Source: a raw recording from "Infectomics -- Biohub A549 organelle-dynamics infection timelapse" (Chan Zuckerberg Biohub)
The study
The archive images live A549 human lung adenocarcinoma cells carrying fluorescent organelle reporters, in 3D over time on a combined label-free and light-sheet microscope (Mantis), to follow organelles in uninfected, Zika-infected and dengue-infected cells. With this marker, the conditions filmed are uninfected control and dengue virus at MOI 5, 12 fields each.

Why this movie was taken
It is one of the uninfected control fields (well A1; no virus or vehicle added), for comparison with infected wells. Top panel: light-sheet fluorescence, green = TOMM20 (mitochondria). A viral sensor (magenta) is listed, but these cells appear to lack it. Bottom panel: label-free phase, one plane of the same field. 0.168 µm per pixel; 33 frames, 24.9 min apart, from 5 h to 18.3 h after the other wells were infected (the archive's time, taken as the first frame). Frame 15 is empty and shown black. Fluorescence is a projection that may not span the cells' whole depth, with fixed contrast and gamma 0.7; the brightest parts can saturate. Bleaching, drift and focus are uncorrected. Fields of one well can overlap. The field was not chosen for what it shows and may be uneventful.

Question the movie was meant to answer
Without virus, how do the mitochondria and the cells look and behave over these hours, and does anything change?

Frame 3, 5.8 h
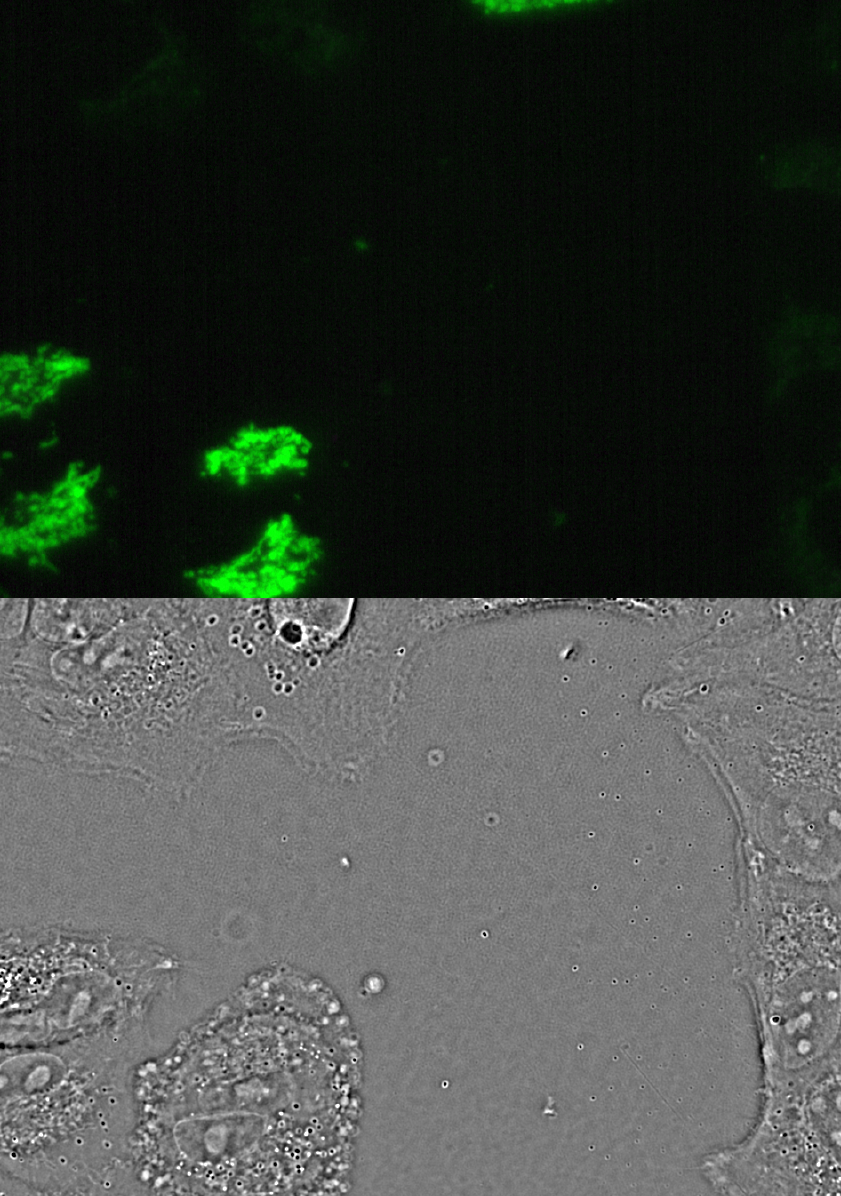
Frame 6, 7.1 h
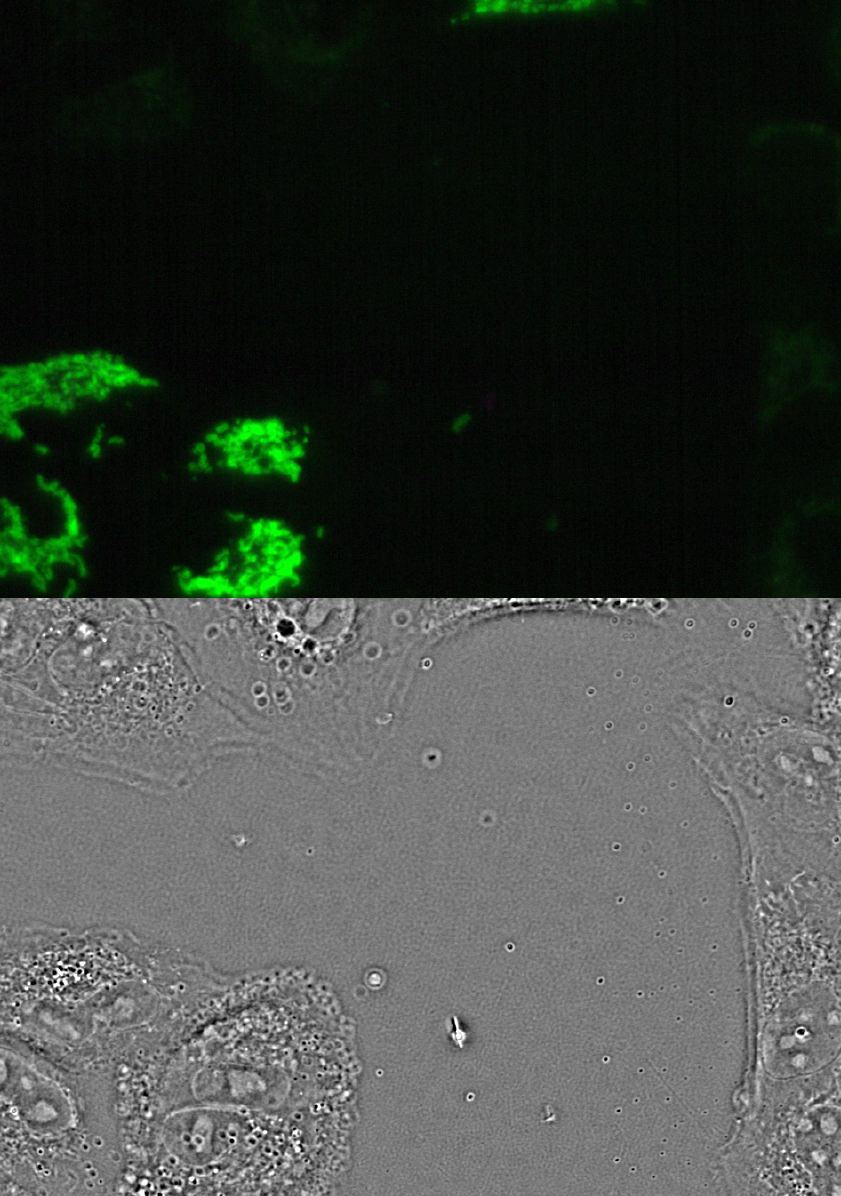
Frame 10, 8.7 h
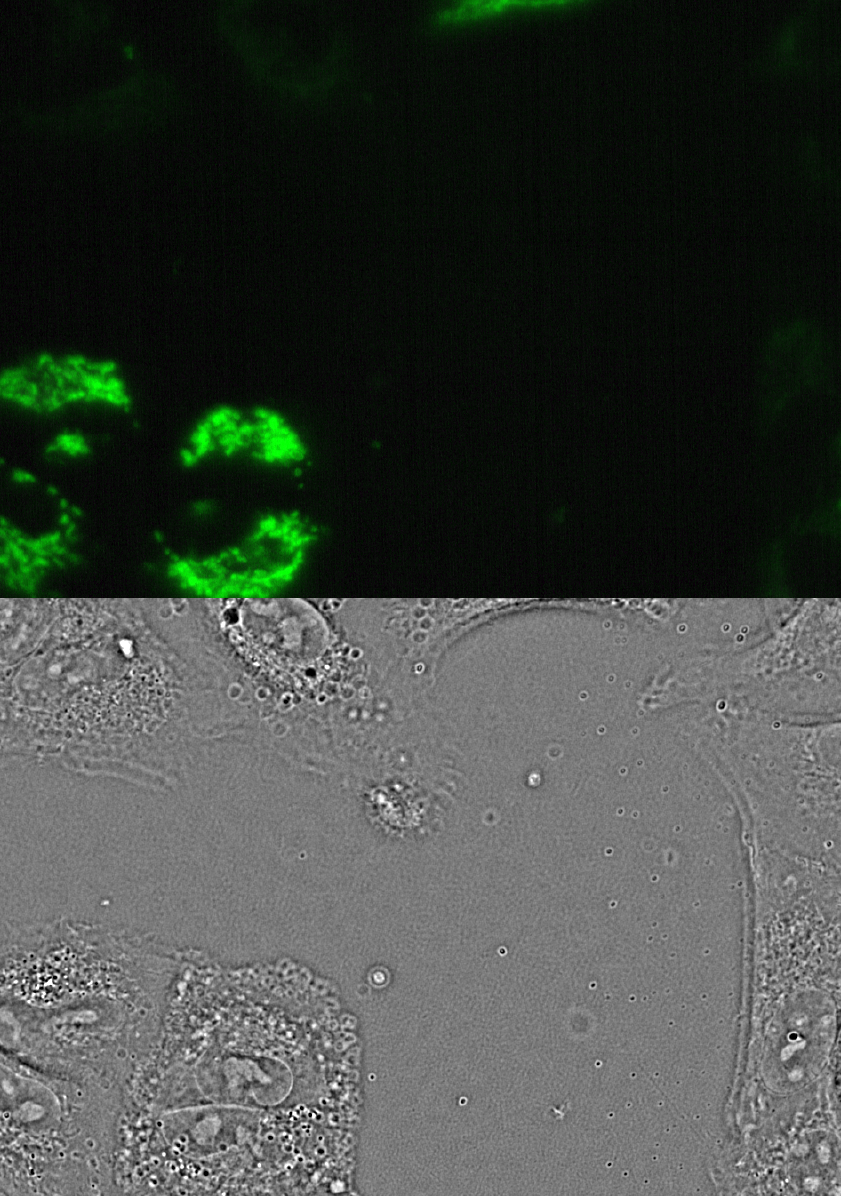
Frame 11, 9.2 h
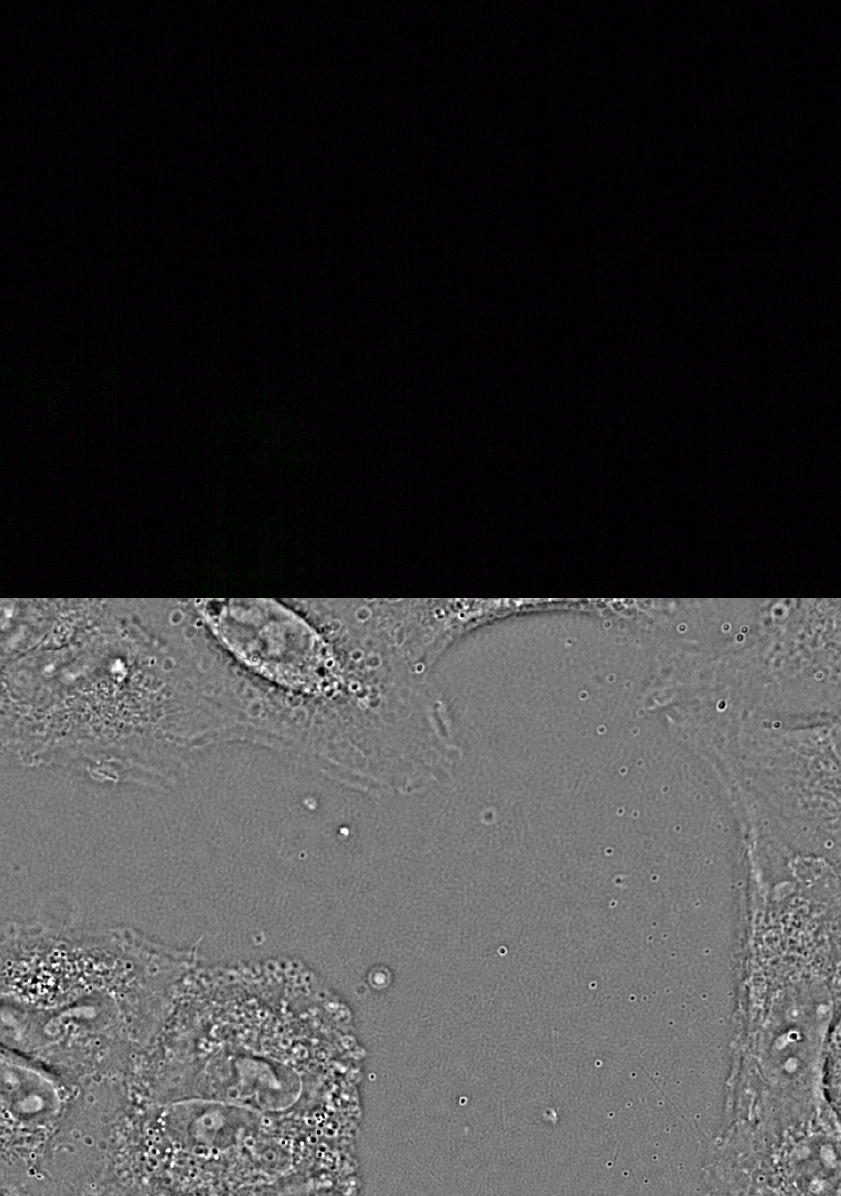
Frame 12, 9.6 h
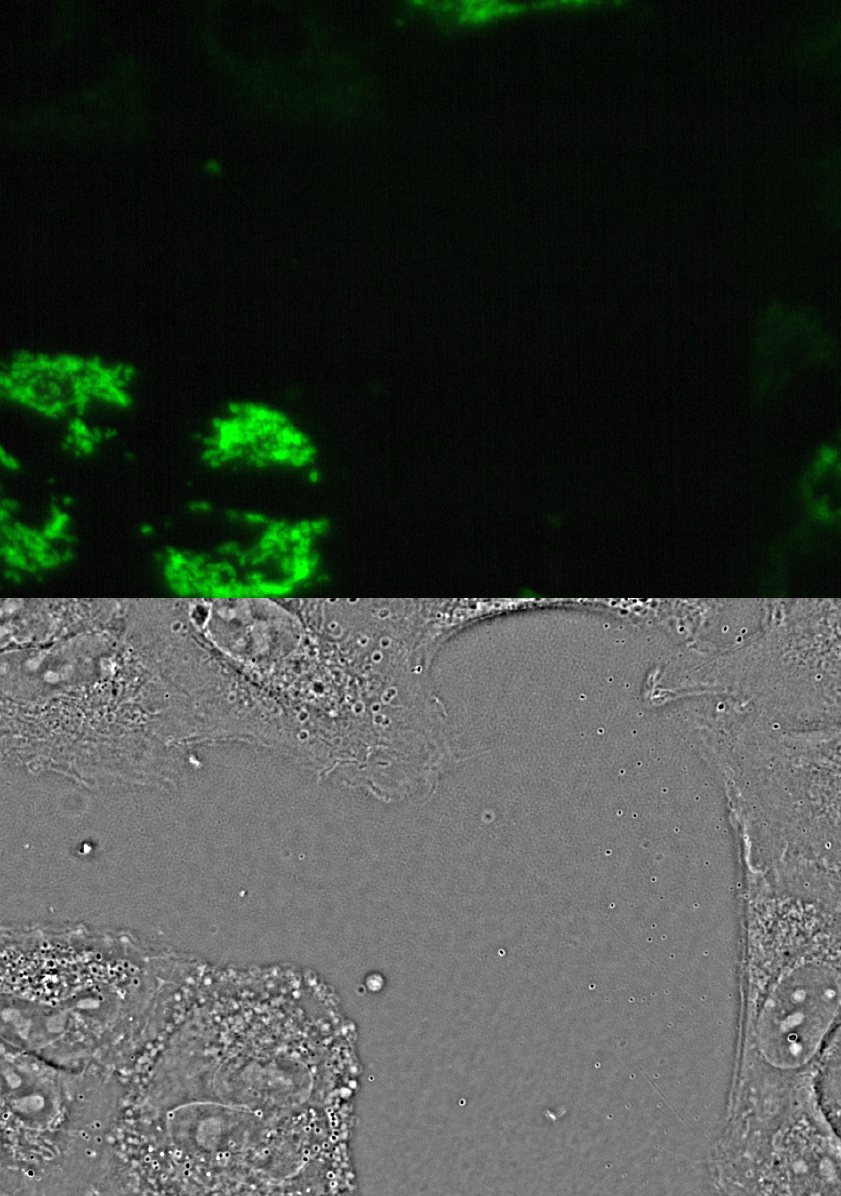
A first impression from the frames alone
Mitochondria seem to drift slowly from strands and mesh to short, rounded grains without virus. Frames: from 5.8 to 10.0 h the migrator and the pair show strands, branches and open mesh. From about 12 h, and clearly at 15.0-18.3 h, the same cells show mostly rounded or short oval profiles, still perinuclear. The notes deny wholesale fragmentation, but side by side the sheets suggest a gradual shift in interphase cells. Knowledge: light dose, nutrient change and cell-cycle stage can all shorten mitochondria. Inference: a slow control-side shift toward fission or swelling could be mistaken for a dengue effect. Focus drift, crowding in projection and rising background could imitate it.

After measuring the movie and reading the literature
Virus-free cells' mitochondria become slightly less strand-like
During 13 hours of filming without virus, mitochondria in human lung cancer cells look slightly less strand-like (lower in 40 of 46 tracked cell regions, though individually clear in only 10), but whether they truly shorten or merely lie less parallel as cells spread is not settled.

The first reader saw mitochondria in uninfected A549 cells turn from strands and mesh into short, rounded grains. A smaller and less specific change is there.

What speaks against the reader comes first. In this movie, object length and aspect ratio do not change significantly in the migrator or the upper pair cell, nor among isolated mitochondria. The upper pair cell already held round, ring-like mitochondria at 5 h, and the migrator still shows strands at the end.

What is seen is a loss of strand-like texture. In the migrator, local coherency falls from 0.514 to 0.474, as a step between about 10.0 and 11.2 h followed by a plateau. Blurring early frames raises this measure, an offset leaves it alone, and added noise needs to be well above what was measured to imitate it. It responds to known cases: synthetic filaments of different length and a dying cell.

It repeats. Field averages fall in all five other movies opened, including one dengue field. Among tracked regions of the five uninfected fields, 40 of 46 fall, but only 10 do so individually at p<0.05, and one rises. In the dengue field 12 of 15 fall. At most three wells are independent, and one infected field cannot say whether dengue adds anything.

Why it happens is untested. Coherency also drops when neighbouring mitochondria stop lying parallel. In the migrator, alignment on a larger scale falls at the same step while the cell spreads, and correcting for this weakens the trend in every movie and abolishes it in A1_000000. In favour of true shortening, isolated mitochondria become less elongated in five of six movies, though a flat A4 cell where single tubules are easiest to see hardly changes. I put shortening as a contributor at about 45%. Light dose, culture age and medium cannot be separated, because no unfilmed or twice-filmed well is available.

The images are 2D projections with gamma and fixed contrast. A change in cell thickness or in the depth captured could alter overlap and so coherency; only the 3D stacks could exclude that.

The record has no paper. The nearest opened paper, PMC7993880, reports round, swollen mitochondria in ordinary A549 cultures, more frequent with time after seeding, yet stable over 4 h of filming. What remains new is a small texture trend in this plate's controls, of use mainly as a reminder that infected series need time-matched controls.

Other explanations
1. Spreading, division and loss of parallel alignment, with no length change (about 45% as the main cause). For: alignment and coherency step together in the migrator, segmented area grows, and partial trends shrink; object number rises in the control fields. Against: isolated objects lose elongation in 5 of 6 movies. The migrator's cluster does not become rounder (axis ratio 2.12 early, 2.07 late), so 'it stopped being an elongated cell' is not the reason.
2. Light dose: published cause of shape change in dye-stained fibroblasts. Common to all filmed fields, but there is no unfilmed or low-light well here. Untested; cannot be given more than about 25%.
3. Culture age or medium: A549 round mitochondria rise with time after seeding and with glutamine. The record states no medium or seeding time. Untested.
4. Focus, bleaching, background, noise: about 12%. Simulated blur and offset do not produce it. Changing depth captured in the projection was not testable.
5. Virus: ruled out as a requirement, since the fall is in uninfected fields; whether dengue adds to it cannot be told from one field.

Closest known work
Nearest, opened in passages: PMC7993880. A549 cells in ordinary culture carry swollen, round mitochondria whose incidence rises with time after seeding and with glutamine (possibly glucose). Same: cell line, round or ring-like Tom20-positive profiles, change with culture time. Differs: population counts; 4 h live films with stable bulbs; no 13 h within-field trend. What is left as new is only a small quantified texture trend in this plate's uninfected controls.
PMC11853634 (opened in passages): light exposure changes mitochondrial shape over imaging time; fibroblasts with red dyes, pearl-necklace form.
Not opened, openings of abstracts only: PMC6277708 (blue light up to 12 h and fission in retinal R28 cells); PMC13762018 (culture time, medium replacement, TOMM20 and mitochondrial size in HEK293); PMC13418484 (mitochondrial shape during dengue infection in Huh-7).

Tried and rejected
Simulated focus loss, bleaching, background offset and noise at measured levels: none reproduces the fall. Swelling: mask width rises by area/skeleton, but by distance transform it is flat in the main movie (4.50 to 4.51) and falls slightly in the dengue field, so swelling is not claimed. A flat, well-spread A4 cell, the best place to see single tubules, shows almost nothing: coherency 0.48 to 0.47, rho -0.10, isolated length 9.31 to 8.71 px; the A1_001000 mid cell is unchanged at 0.46. Whole-field skeleton length does not change in the main movie or the other two A1 fields. Sharpness spikes in A4_001001 frames 26, 30 and 31: these frames have ordinary content, the cause of the spikes was not found, and leaving them out does not change the trend (rho -0.84). Six dim or empty frames of the main movie (2, 11, 14, 15, 24, 30) were left out. My earlier idea that the migrator became less elongated was not borne out. A stricter per-mitochondrion test needs the 3D stacks and could not be run.

